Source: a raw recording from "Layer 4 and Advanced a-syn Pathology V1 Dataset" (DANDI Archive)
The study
Alpha-synuclein preformed fibrils, which seed Lewy-like aggregates, were injected into mouse primary visual cortex (V1), and neuronal calcium was imaged there in live mice months later. The collection covers layer 4 (3-6 months after injection) and, in another mouse line, advanced pathology.

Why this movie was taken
It is one of many routine runs, not chosen for what it shows. It films Scnn1a-Cre:GCaMP8s mouse 1304, 3 months after injection; the file does not say whether this mouse got fibrils or was a control. The run is labelled DG, read as drifting gratings; stimulus times are not stored. Two-photon imaging of GCaMP8s, mainly in layer 4 excitatory neurons: it brightens when they fire and does not label aggregates. Left: fluorescence, fixed contrast. Right: rise above baseline (dF/F against each pixel's 30th percentile in this clip), black 0% to white +44%; fine speckle is noise, embossed edges are tissue motion. Excerpt of raw frames 466-1065 of 1500 (10 per s), 4 averaged per frame: 150 frames, 0.4 s apart, 0 to 59.6 s. Frames rigidly aligned and smoothed; bleaching not corrected. Spatial scale not recorded; the picture may be rotated or mirrored.

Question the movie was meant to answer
Which cells, if any, change in calcium signal during the visual stimulation run, when, where, and together or separately?

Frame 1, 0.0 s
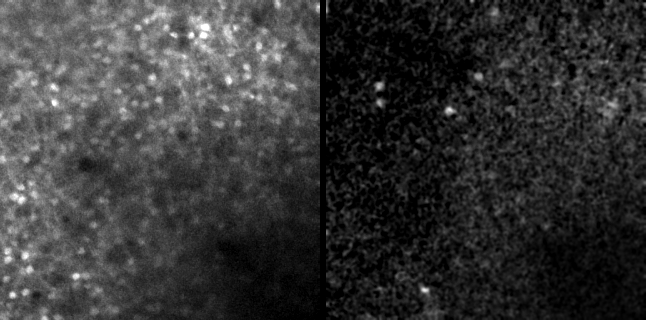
The tissue is primary visual cortex of a live mouse, where Scnn1a-Cre puts GCaMP8s mainly into layer 4 excitatory neurons. These cells receive visual input from the thalamus and pass it to other cortical layers and neighbours. When one fires, calcium enters through voltage-gated channels and GCaMP8s brightens within tens of milliseconds, then fades over a few hundred, so each 0.4 s frame blurs spikes into bursts. In healthy mouse V1, many such cells prefer particular grating orientations and directions, so drifting gratings should recruit different sparse subsets in turn. Alpha-synuclein aggregates could disturb that by altering synapses or excitability, but this animal's treatment is unknown.

At this moment the network is mostly quiet, with sparse firing. Dozens of somata are visible by resting fluorescence, yet only a few rise clearly above their own baseline: two close neighbours, a third cell some distance away, a weaker one beyond it, and one far off near the lower edge. The densely labelled patch shows only a weak haze. Many bright somata show no rise, so their brightness probably reflects expression or resting calcium. The dim corner probably has weaker labelling or is optically shadowed, so silence there means little. One frame cannot tell whether a grating drives these cells.

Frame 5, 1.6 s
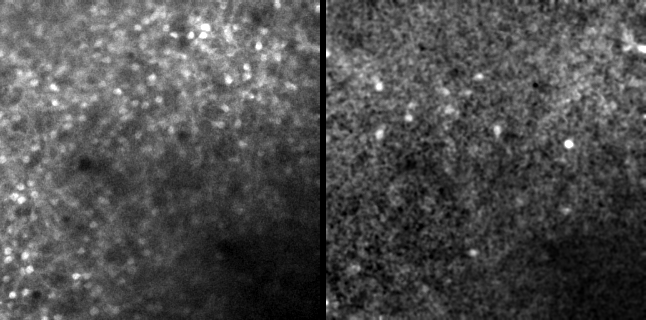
The active set turns over within 1.6 s as different layer 4 neurons take up firing at different moments. In the close pair, one neuron brightens and stays high while its neighbour fades by 0.8 s, so adjacent cells are not locked together; the most distant early cell also goes quiet. Two previously silent neurons, far apart, rise at 0.8 s and strengthen by 1.2 s. One stays bright, probably through continued spiking because GCaMP8s would otherwise fade quickly, while the other declines. By 1.6 s at least three more somata have joined.

A weak, diffuse rise also builds between the somata across much of the labelled tissue. It probably includes calcium in dendrites and axons, suggesting broader network drive from a new grating or a rise in arousal. However, the tissue shifted around 0.8 s, especially in the dense patch, so a small focus change could contribute. Without stimulus times, visual and spontaneous recruitment remain indistinguishable.

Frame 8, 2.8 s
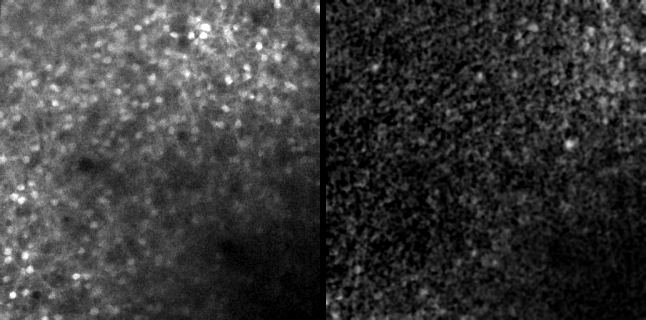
The layer 4 population is falling back toward quiet after the brief recruitment that peaked near 1.6 s. Most of the roughly ten active neurons dim sharply by 2.0 s, consistent with their bursts ending and calcium being cleared. They do not all stop together: the brightest cell, near the edge of the poorly labelled region, stays high through 2.0 s and then weakens by 2.8 s. This slow decline probably reflects tapering spiking rather than indicator decay alone. Another neuron brightens at 2.0 s beside a fading cell, then declines itself, so close neighbours still fire at different times.

The diffuse signal between somata outlasts most of the bursts, persisting in the dense patch at 2.4 s before dropping across the field by 2.8 s. Shared synaptic drive or arousal may have eased, but tissue motion at 2.4 s makes a focus change plausible too. An ending grating could produce this shutdown, as could a spontaneous lull.

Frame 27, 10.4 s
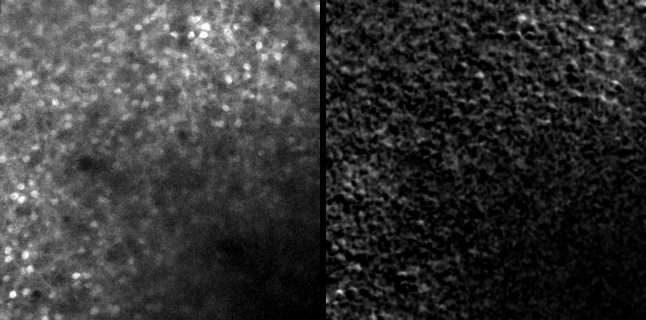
The layer 4 network swings between shared lulls and renewed activity. The diffuse signal between somata falls to baseline almost everywhere by 4.0 s, returns within 0.8 s, ebbs unevenly into a second lull at 7.6 to 8.0 s, surges at 9.2 s and is fading at 10.4 s. Such coordinated swings probably reflect calcium in dendrites and axons under common drive, from successive gratings or changing arousal. The two lulls lie about four seconds apart, which would suit regularly timed gratings, but there are too few cycles to call this rhythmic. The tissue shifts at 4.8 s and then holds its new position through both the second lull and the surge, so sideways displacement alone does not produce them.

Somatic firing stays sparse. At 9.2 s, at least three separated neurons brighten with the diffuse surge and are back near baseline by 10.4 s, fitting brief bursts during shared input. One other neuron, near the dense patch, was already weakly raised at 4.0 s and stays up through the second lull. It brightens just as the tissue shifts, so a displaced edge probably adds to its plateau, although some continued spiking is possible.

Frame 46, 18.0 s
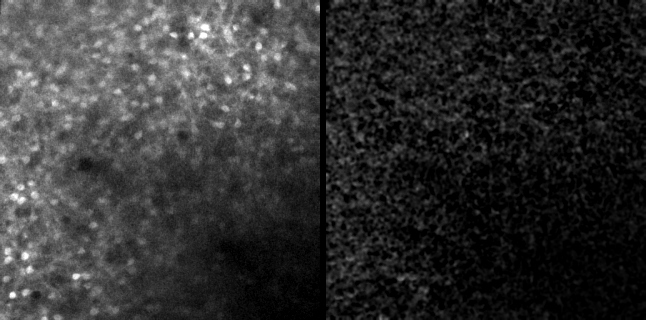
Layer 4 activity continues to swing between lulls and brief recruitment, ending near quiet at 18.0 s. Lulls at 11.2 and 15.2 s continue the spacing of roughly four seconds seen since 4.0 s, which begins to look like a regular external drive such as timed gratings. At 12.8 s a few neurons in the dense patch brighten, along with one near the edge of the poorly labelled region. The edge cell is only faint at 15.6 s, but it rises again at 16.8 s with several dense-patch cells. Two of those probably also took part at 12.8 s, while the strongest cell then is not prominent now. This partial overlap suggests common drive reaching a changing subset.

The diffuse signal nearly vanishes from the dense patch at 15.2 to 15.6 s but persists at the opposite side of the labelled tissue, then rises broadly at 16.8 s. Displacement has settled by then, which favours neural activity, although focus could still change. The cell that stayed raised near the dense patch loses most of its signal as the tissue returns at 13.6 s and regains some when the tissue shifts again at 14.4 s, so displacement explains much of its plateau.

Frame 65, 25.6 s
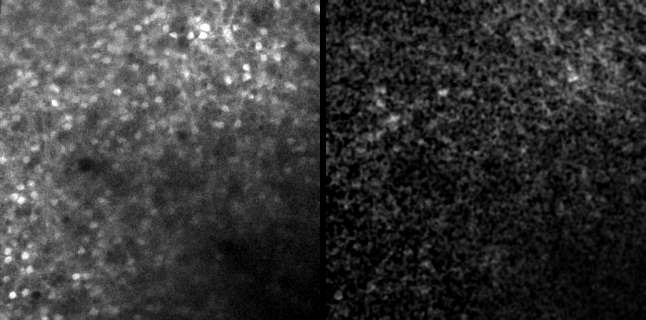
A small group of layer 4 neurons fires strongly, then the tissue drops into its deepest lull so far. At 19.2 s two distant cells brighten. The one at the tissue edge is quiet by 20.4 s, while the more central one, also active in the opening frame, remains high through 21.6 s, so it probably keeps spiking. A third neuron, the upper cell of the opening pair, is only weak at 20.4 s but outlasts the central cell and is still the strongest at 22.4 s, as weaker cells and the dense patch's diffuse signal join. This staggered recruitment suggests cells with different tuning or thresholds, rather than one synchronous volley.

At 24.0 to 24.4 s, with only a trace left in that third cell, nearly the whole field is below baseline, even the sparsely labelled region. Resting somata keep their size and place, so a shared fall in neuropil calcium explains this better than lost focus. With a shallow dip near 19.6 s, the lulls still recur about every four seconds, as regularly timed gratings could impose. At 25.6 s diffuse signal returns with a weak, partly different active set, including a dense-patch pair; the central cell stays quiet, but its near neighbour, weakly active at 21.6 s, rises again.

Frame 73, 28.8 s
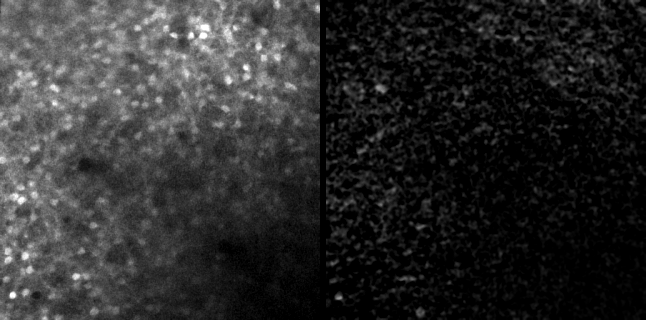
The layer 4 population passes a brief turn of firing from cell to cell, then drops into another near-total lull at 28.0 to 28.4 s. In the dense patch, the pair active at 25.6 s fades as a neuron nearer the margin brightens at 26.0 s and stays weakly high through 26.8 s. A neuron in the bright cluster peaks at 26.8 s, even as the diffuse signal around it falls. The same small site also rose at 22.8 s as the previous swing ended, so this cell may prefer the end of each event rather than its start. It is already fading at 27.2 s, when a distant neuron at the opposite side of the labelled tissue briefly rises with renewed diffuse signal.

One neuron on that opposite side is raised from 27.2 s, stays faintly visible through the lull and remains at 28.8 s, suggesting continued spiking. The lull comes about four seconds after the one at 24.0 s, and the diffuse signal partly returns within 0.4 s of it. Such regular timing, without tissue displacement or blurring of resting somata, favours a stimulus-paced drop in neuropil calcium. In layer 2/3 of mouse V1, neuropil follows gratings more reliably than single cells do (PMC5519560).

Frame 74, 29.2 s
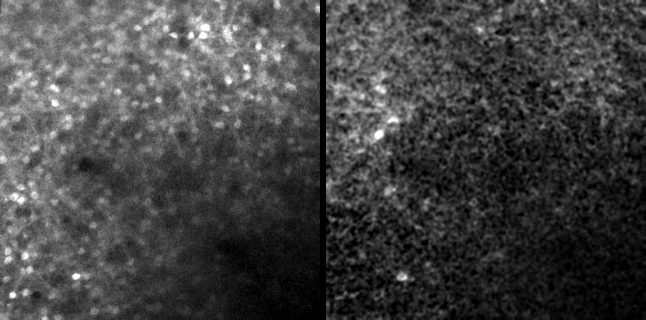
Layer 4 comes out of the lull within 0.4 s as a new subset of neurons fires. Two close neighbouring signals, barely above baseline at 28.8 s, brighten sharply by 29.2 s; the lower one is a compact soma-sized spot, while the other is crescent-shaped. The tissue has not shifted since 28.8 s, so the crescent is real calcium signal, perhaps a curved dendrite reaching toward the lower soma or the rim of a neighbouring cell. A separate, brightly labelled neuron farther away rises too, and a weaker one appears between it and the pair. The brightest cell of the previous frame, above the pair, stays active, so the new burst adds to ongoing firing.

The diffuse signal returns at the same time, probably from dendrites and axons sharing excitatory drive. It is strongest around and above the pair and weak near several bright, now quiet somata at the lower edge. That unevenness favours regional neural input over a uniform optical recovery. The surge follows the previous one by about four seconds, so a new grating is the simplest trigger, although an arousal shift remains possible.

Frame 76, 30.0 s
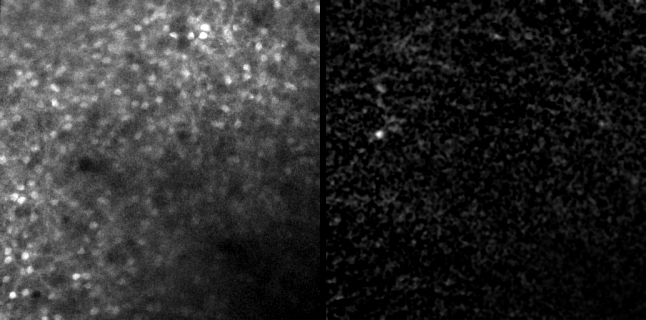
The recruitment lasts under a second and then collapses, leaving one layer 4 neuron clearly active. The lower cell of the pair stays bright through 29.6 s and remains the strongest at 30.0 s, so it probably kept spiking. The crescent beside it has largely faded by 29.6 s, as have the distant, brightly labelled neuron and the weaker cell between them, consistent with brief calcium rises. The neuron above the pair persists through 29.6 s but is faint by 30.0 s.

One or two dense-patch somata rise at 29.6 s and are nearly gone 0.4 s later, so recruitment was staggered across the tissue. The diffuse signal then drops almost everywhere, including the sparsely labelled region, about 1.6 s after the last lull ended. The tissue stays in place and resting somata keep their outline, so withdrawal of common drive, such as the end of a grating, is more likely than a focus change. The one remaining cell then marks spiking that outlasts the shared input.

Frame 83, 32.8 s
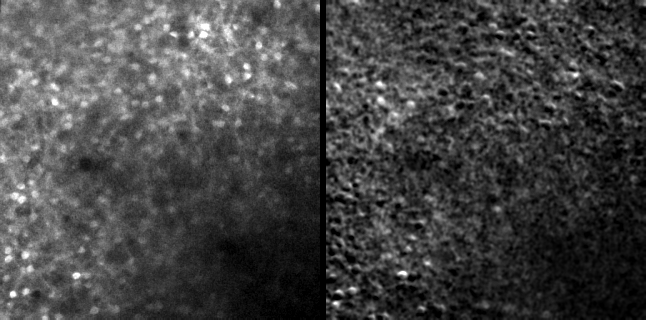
Layer 4 settles into a longer lull, then swings abruptly into broad recruitment. The lower cell of the pair stays active through 30.4 s but is nearly back to baseline by 30.8 s, so its sustained burst has ended. From 31.2 to 32.4 s almost nothing rises, except a few weak dense-patch spots, clearest at 32.0 s. Resting somata stay sharp and in place, making true quiet more plausible here, although a small depth change is still possible.

At 32.8 s diffuse signal surges within 0.4 s. Several compact somata brighten around the former pair, probably including the cell above it, while the lower cell stays weak. A brightly labelled neuron at the far lower edge also rises. Tissue displacement is strong and the image softens, so some of these rises, and some of the diffuse one, may be movement. In other mouse V1 studies running strengthens visual responses (PMC5030095), so an arousal shift could cause both. However, the surge falls about four seconds after the one at 29.2 s, like those before it, so a grating onset fits its timing better.

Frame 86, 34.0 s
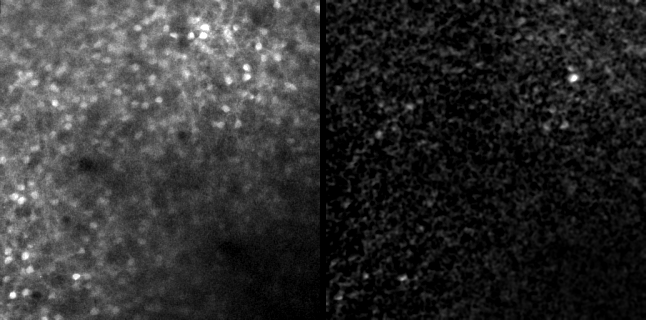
Layer 4 activity passes from one local group to another as the broad recruitment fades. Once displacement eases at 33.2 s, the brightly labelled neuron near the lower edge and several compact somata around the former pair are still elevated, so their rises at 32.8 s were not just movement. A thin, curved streak at 33.2 s joins the pair's lower cell to the site of its crescent. The crescent has returned in the same place and shape, so it is probably part of a dendrite that fills with calcium when this cell fires. As the streak fades, the lower cell itself remains bright through 33.6 s, a second burst after the one around 30 s.

By 33.6 s the rest of this group and the lower-edge neuron have dimmed sharply, while two touching neurons in the dense patch are bright together, the same pair that rose at 25.6 s. The lower one was already raised during the surge; the upper joins only now and has dimmed by 34.0 s, while the lower stays strong. Shared drive followed by continued spiking in one cell would fit. Diffuse signal declines over the same second, more gradually than in some earlier lulls, probably as the shared visual or arousal drive wanes.

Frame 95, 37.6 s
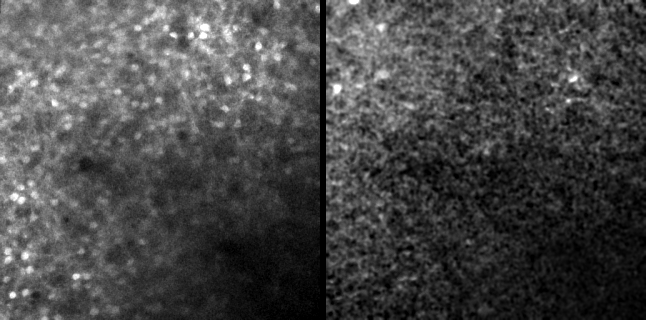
Layer 4 goes from another near-total lull into broad recruitment, with the diffuse signal rising before clear somatic firing. The lower dense-patch neuron, strong at 34.0 s, is almost at baseline by 34.4 s, so its burst had ended. At 34.8 s, as the swing ends, the bright-cluster site that peaked at 26.8 s rises again. Few other somatic signals remain through 35.2 s, and at 35.6 to 36.0 s nearly the whole field is below baseline.

Diffuse signal returns by 36.4 s and builds through 37.6 s, becoming strongest on the labelled side away from the dense patch. Somata stand out from about 37.2 s, when several there brighten, including one strongly at the field's edge. The dense-patch neuron from 34.0 s fires again with a cell just below it, both already rising at 37.2 s. Axonal and dendritic calcium under growing shared drive could precede bursts in this plane, as could firing in out-of-focus cells. The tissue holds its position and resting somata keep their shape throughout this rise, so displacement or depth change is unlikely to create it. Its onset, again about four seconds after the last, favours a grating over an arousal shift.

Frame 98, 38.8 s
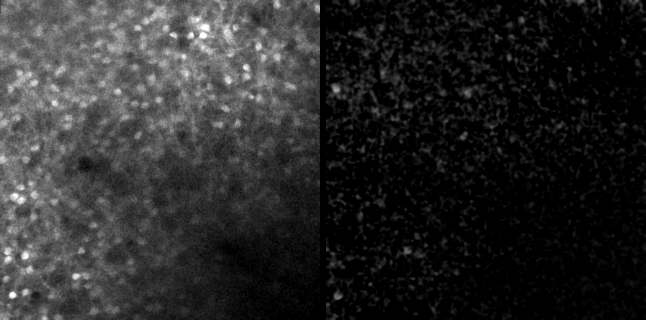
Layer 4's broad recruitment ends in two steps, while firing passes to a small group near the lower edge. By 38.0 s the diffuse signal has weakened sharply and the cell just below the dense-patch neuron has faded, consistent with a brief burst. The dense-patch neuron itself is dimmer but still raised, and fades by 38.4 s. One of the two strong edge neurons dims more slowly, is faint at 38.4 s and remains weakly visible at 38.8 s, perhaps through a few further spikes.

At 38.4 s several lower-edge somata rise, including a brightly labelled one and a neuron barely visible at rest before; both stay weakly elevated at 38.8 s. This late, local recruitment would fit shared drive reaching differently tuned cells, or spontaneous firing.

The remaining diffuse signal then nearly vanishes within 0.4 s. Resting somata neither shift nor change their outline between 37.6 and 38.8 s. Fine processes look clearer probably because the haze of neuropil calcium has gone, so withdrawal of drive is the better explanation.

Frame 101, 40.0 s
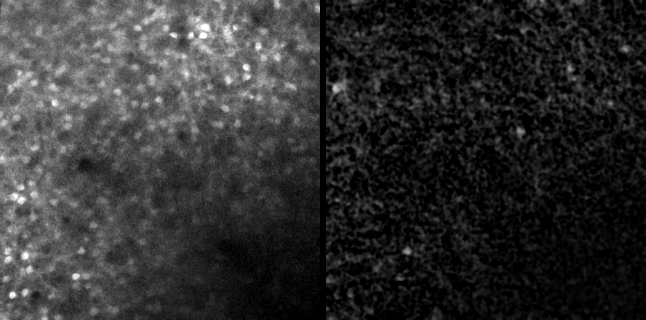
The layer 4 population stays in its lull for most of a second while one neuron fires through it, then shared activity returns. The neuron near the lower edge that was barely visible at rest brightens from 38.8 s to a sharp peak at 39.6 s, though diffuse signal is almost absent around it, and it is dimming by 40.0 s. GCaMP8s would have faded without new spikes, so this cell was probably recruited further, perhaps by its own tuned input or by local excitation. Its rise against the falling background argues against a general optical change.

The persistent edge neuron, faint at 39.6 s, rises again at 40.0 s, suggesting a second burst. Diffuse signal climbs across the labelled tissue at the same time, with a separate soma near the edge of the poorly labelled region and a few weak ones in the dense patch. Renewed shared drive would fit. Fine processes soften, but resting somata hold their position and outline, so returning neuropil calcium probably veils them.

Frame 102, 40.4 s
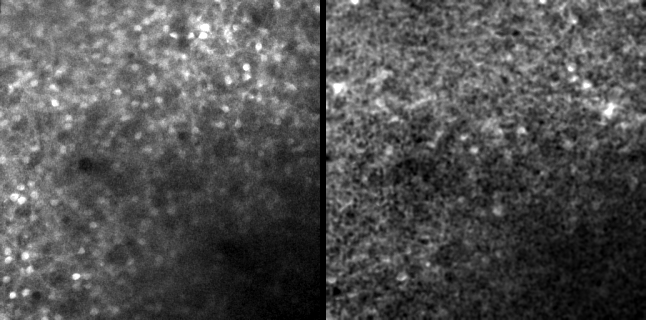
Layer 4 moves from a weak, patchy return of activity into broad recruitment within 0.4 s. The edge neuron strengthens further, supporting a second burst. A dense-patch neuron near the border with the poorly labelled region, only faint at 40.0 s, becomes one of the brightest. Beside it, three neighbouring somata brighten together; the upper two are the pair that fired at 33.6 s. Several isolated somata along that border also rise. The lower-edge neuron that fired through the lull drops into the background, so its burst has ended just as most others begin; it was probably driven by different input.

Diffuse signal surges most in the well-labelled tissue and little in the dim corner, fitting calcium in dendrites and axons under shared excitatory drive, though weak labelling would also mute the corner. Short streaks among the somata may be active dendrites, because the tissue does not move between these frames. Resting somata also keep their outline, so a depth change explains little. The surge again comes about four seconds after the start of the last one, so a grating onset fits better than a chance shift in arousal.

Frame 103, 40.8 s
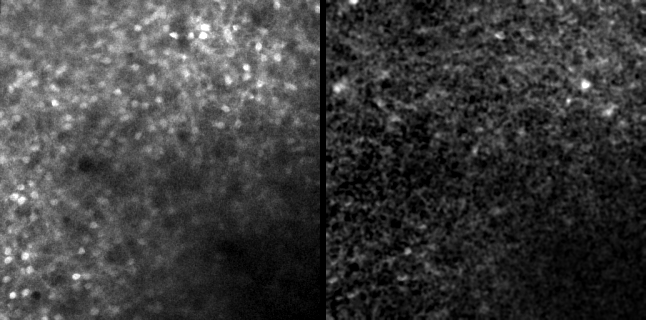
Layer 4's broad recruitment collapses within 0.4 s, but a few neurons outlast it and one becomes more active. In the dense patch, the lowest of the three neighbouring somata strengthens to become the brightest cell, while the upper two drop into the background and the border neuron dims. A cell just below them, last active at 37.6 s, also stands out. Neighbours given the same apparent drive therefore peak at different times, probably because their tuning or thresholds differ. The edge neuron weakens slightly but stays clearly elevated, and most isolated somata along the poorly labelled border fade, consistent with brief bursts.

The diffuse signal falls most in the well-labelled tissue around the edge neuron and somewhat less in the dense patch. The short streaks largely go with it, fitting calcium clearing from dendrites, since the tissue has not moved. Withdrawn shared drive would explain the drop. Resting dense-patch somata show no narrowing that would signal a depth change, and one strengthening cell would be hard to explain that way.

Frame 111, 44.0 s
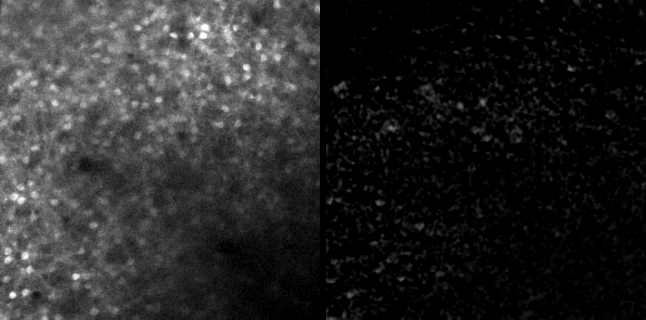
Layer 4 stays mostly quiet after the broad recruitment, with only small, brief bursts in changing places. The dense-patch neuron that had strengthened is much dimmer by 41.2 s and gone by 42.0 s, and the edge neuron fades with it, consistent with both bursts ending.

One upper dense-patch neuron then brightens sharply at 42.4 s, holds through 42.8 s and is gone by 43.6 s. It lies at the bright-cluster site that rose at 22.8, 26.8 and 34.8 s, always as a swing was ending. Such timing would fit a response to the end of each grating. A brightly labelled lower-edge neuron stays weakly raised from 42.0 to 42.8 s. By 43.6 s the diffuse signal has moved to a band across the middle and side of the labelled tissue, with one compact soma active there. That soma is still faintly raised at 44.0 s, after most of the band has faded.

This shift between regions could reflect local drive to different subsets. However, the upper edge falls below baseline while faint soma outlines appear in the band, so a slight tilt of the tissue cannot be ruled out, although no clear displacement accompanies it.

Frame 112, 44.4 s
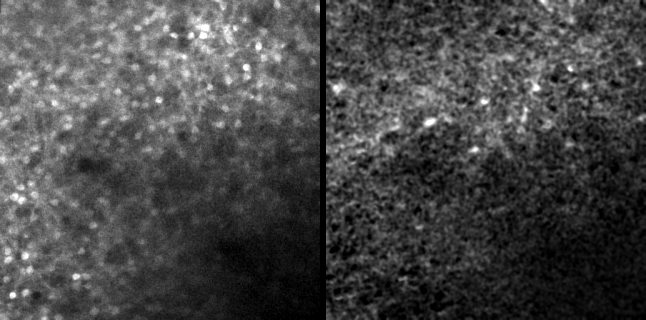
Layer 4 jumps from near-quiet into broad recruitment within 0.4 s. A central neuron that was already faintly raised strengthens into a compact, bright soma, while its close neighbour, about as bright before, drops into the background, so activity in these two cells diverges as shared drive seems to rise. Several scattered neurons that showed no clear rise at 44.0 s also brighten, including two near the border with the poorly labelled region and a couple toward the dense patch. Abrupt, sparse recruitment would fit a new grating reaching only the best-tuned or most excitable cells. The onset falls about four seconds after the one at 40.4 s, which makes an arousal shift the weaker explanation.

Diffuse signal returns across most of the well-labelled tissue, including the upper edge that had been below baseline, but stays weaker around the bright lower-edge somata. Calcium in dendrites and axons is a likely source. Several rises are oblique or streaked, including the strongest, elongated one. The tissue has not shifted and resting somata keep their outline, so these are more likely active cells with part of a dendrite than displaced edges.

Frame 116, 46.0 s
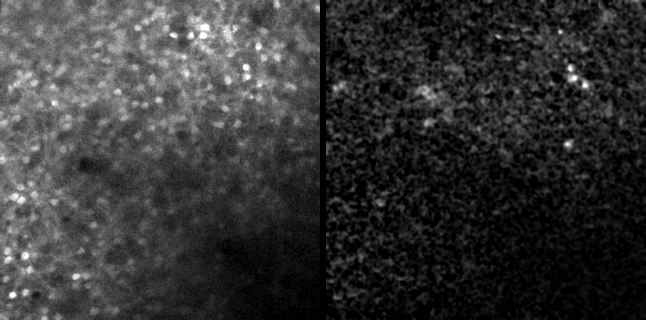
Layer 4's shared recruitment fades in just over a second, while a tight group of dense-patch neurons takes over. Diffuse signal is strongest at 44.8 s, when displacement may add to it, and is largely gone by 46.0 s. Many scattered neurons fade with it. The elongated rise from 44.4 s settles into a compact spot by 45.2 s, once movement eases, so that neuron probably did fire; it then weakens slowly, below a hazy patch that may be local neuropil or out-of-focus cells.

In the dense patch, the three neighbours recruited together at 40.4 s fire again. The lowest and, more weakly, the upper are active by 44.8 s; the middle one joins last, and all three are bright at 45.6 and 46.0 s. The middle one brightens visibly in raw fluorescence too. Their repeated but staggered recruitment suggests shared local input or mutual excitation, with continued spiking. A separate neuron near the poorly labelled border also persists; it is the cell that was brightest at 1.6 s. Another, far below, flashes only around 45.2 s. Their selective persistence argues against depth change, and could reflect grating preference or spontaneous firing.

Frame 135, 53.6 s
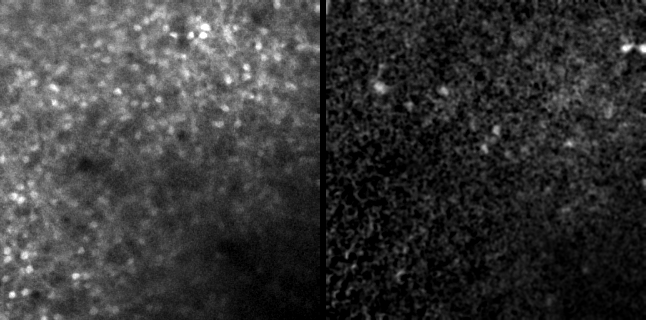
Layer 4 falls into a near-total lull, is broadly recruited again, and then hands firing to a different, sparser set. The dense-patch trio is essentially quiet by 47.2 s, and at 47.6 to 48.0 s almost nothing in the field is above baseline. The trio's lowest member fires again at 48.4 s, clearly ahead of the others, and all three are active within the surge at 49.6 s. This is their third joint appearance since 40.4 s, suggesting shared input to these neighbours from recurring gratings or a recurring spontaneous pattern.

The surge from 49.2 to 50.4 s also recruits a tight cluster and several scattered somata on the opposite side, where the diffuse signal is strongest at 49.6 s. Most are weak or quiet by 51.2 s. The neuron near the poorly labelled border fires at 49.6 s and is raised again at 52.4 and 53.6 s, so it joins several different active sets.

As the diffuse signal sinks around 52.4 s, the upper cell of the opening pair brightens again on that opposite side. It strengthens by 53.6 s, with a faint streak that may be its dendrite. A cell at the dense-patch edge of the field, bright from 51.6 s, gains an active neighbour by 53.2 s. Their selective rise argues for spiking. In the deep lull, resting somata keep their outline, so lost neuropil calcium explains it better than depth change.

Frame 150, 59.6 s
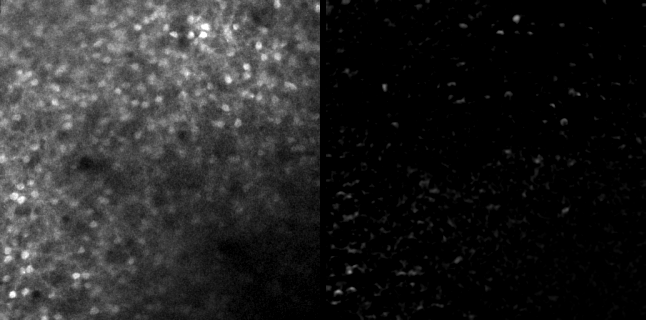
Layer 4 ends the clip as it has run throughout, with brief bursts in changing cells between shared lulls. The dense-patch edge pair dims unevenly by 54.4 s and is nearly gone in the lull from 55.2 to 56.0 s. The opposite-side neuron weakens; a compact signal beside its site persists through 57.6 s, but the tissue is displaced here, so this may be partly an edge.

At 56.4 s diffuse signal returns mainly to the dense patch, where the upper two of the recurring trio fire together. It dips again by 57.2 s and is widespread at 57.6 s. A neuron then fires strongly in the poorly labelled region and is fading by 58.4 s, confirming that active cells lie there. A bright lower-edge neuron rises at 54.4 s and again at 58.4 s, and the bright-cluster site follows at 54.8 and 58.8 s. Both rise four seconds apart as diffuse signal falls, so these cells are probably tied to the same cycle but respond late, perhaps to the end of a grating.

By 59.6 s nearly everything is at or below baseline, except the last trace of the bright-cluster cell and crescents that are probably displaced edges. Resting somata keep their outline, so depth change need not explain this lull. The four-second pacing favours grating drive, but without stimulus times it cannot be proved.

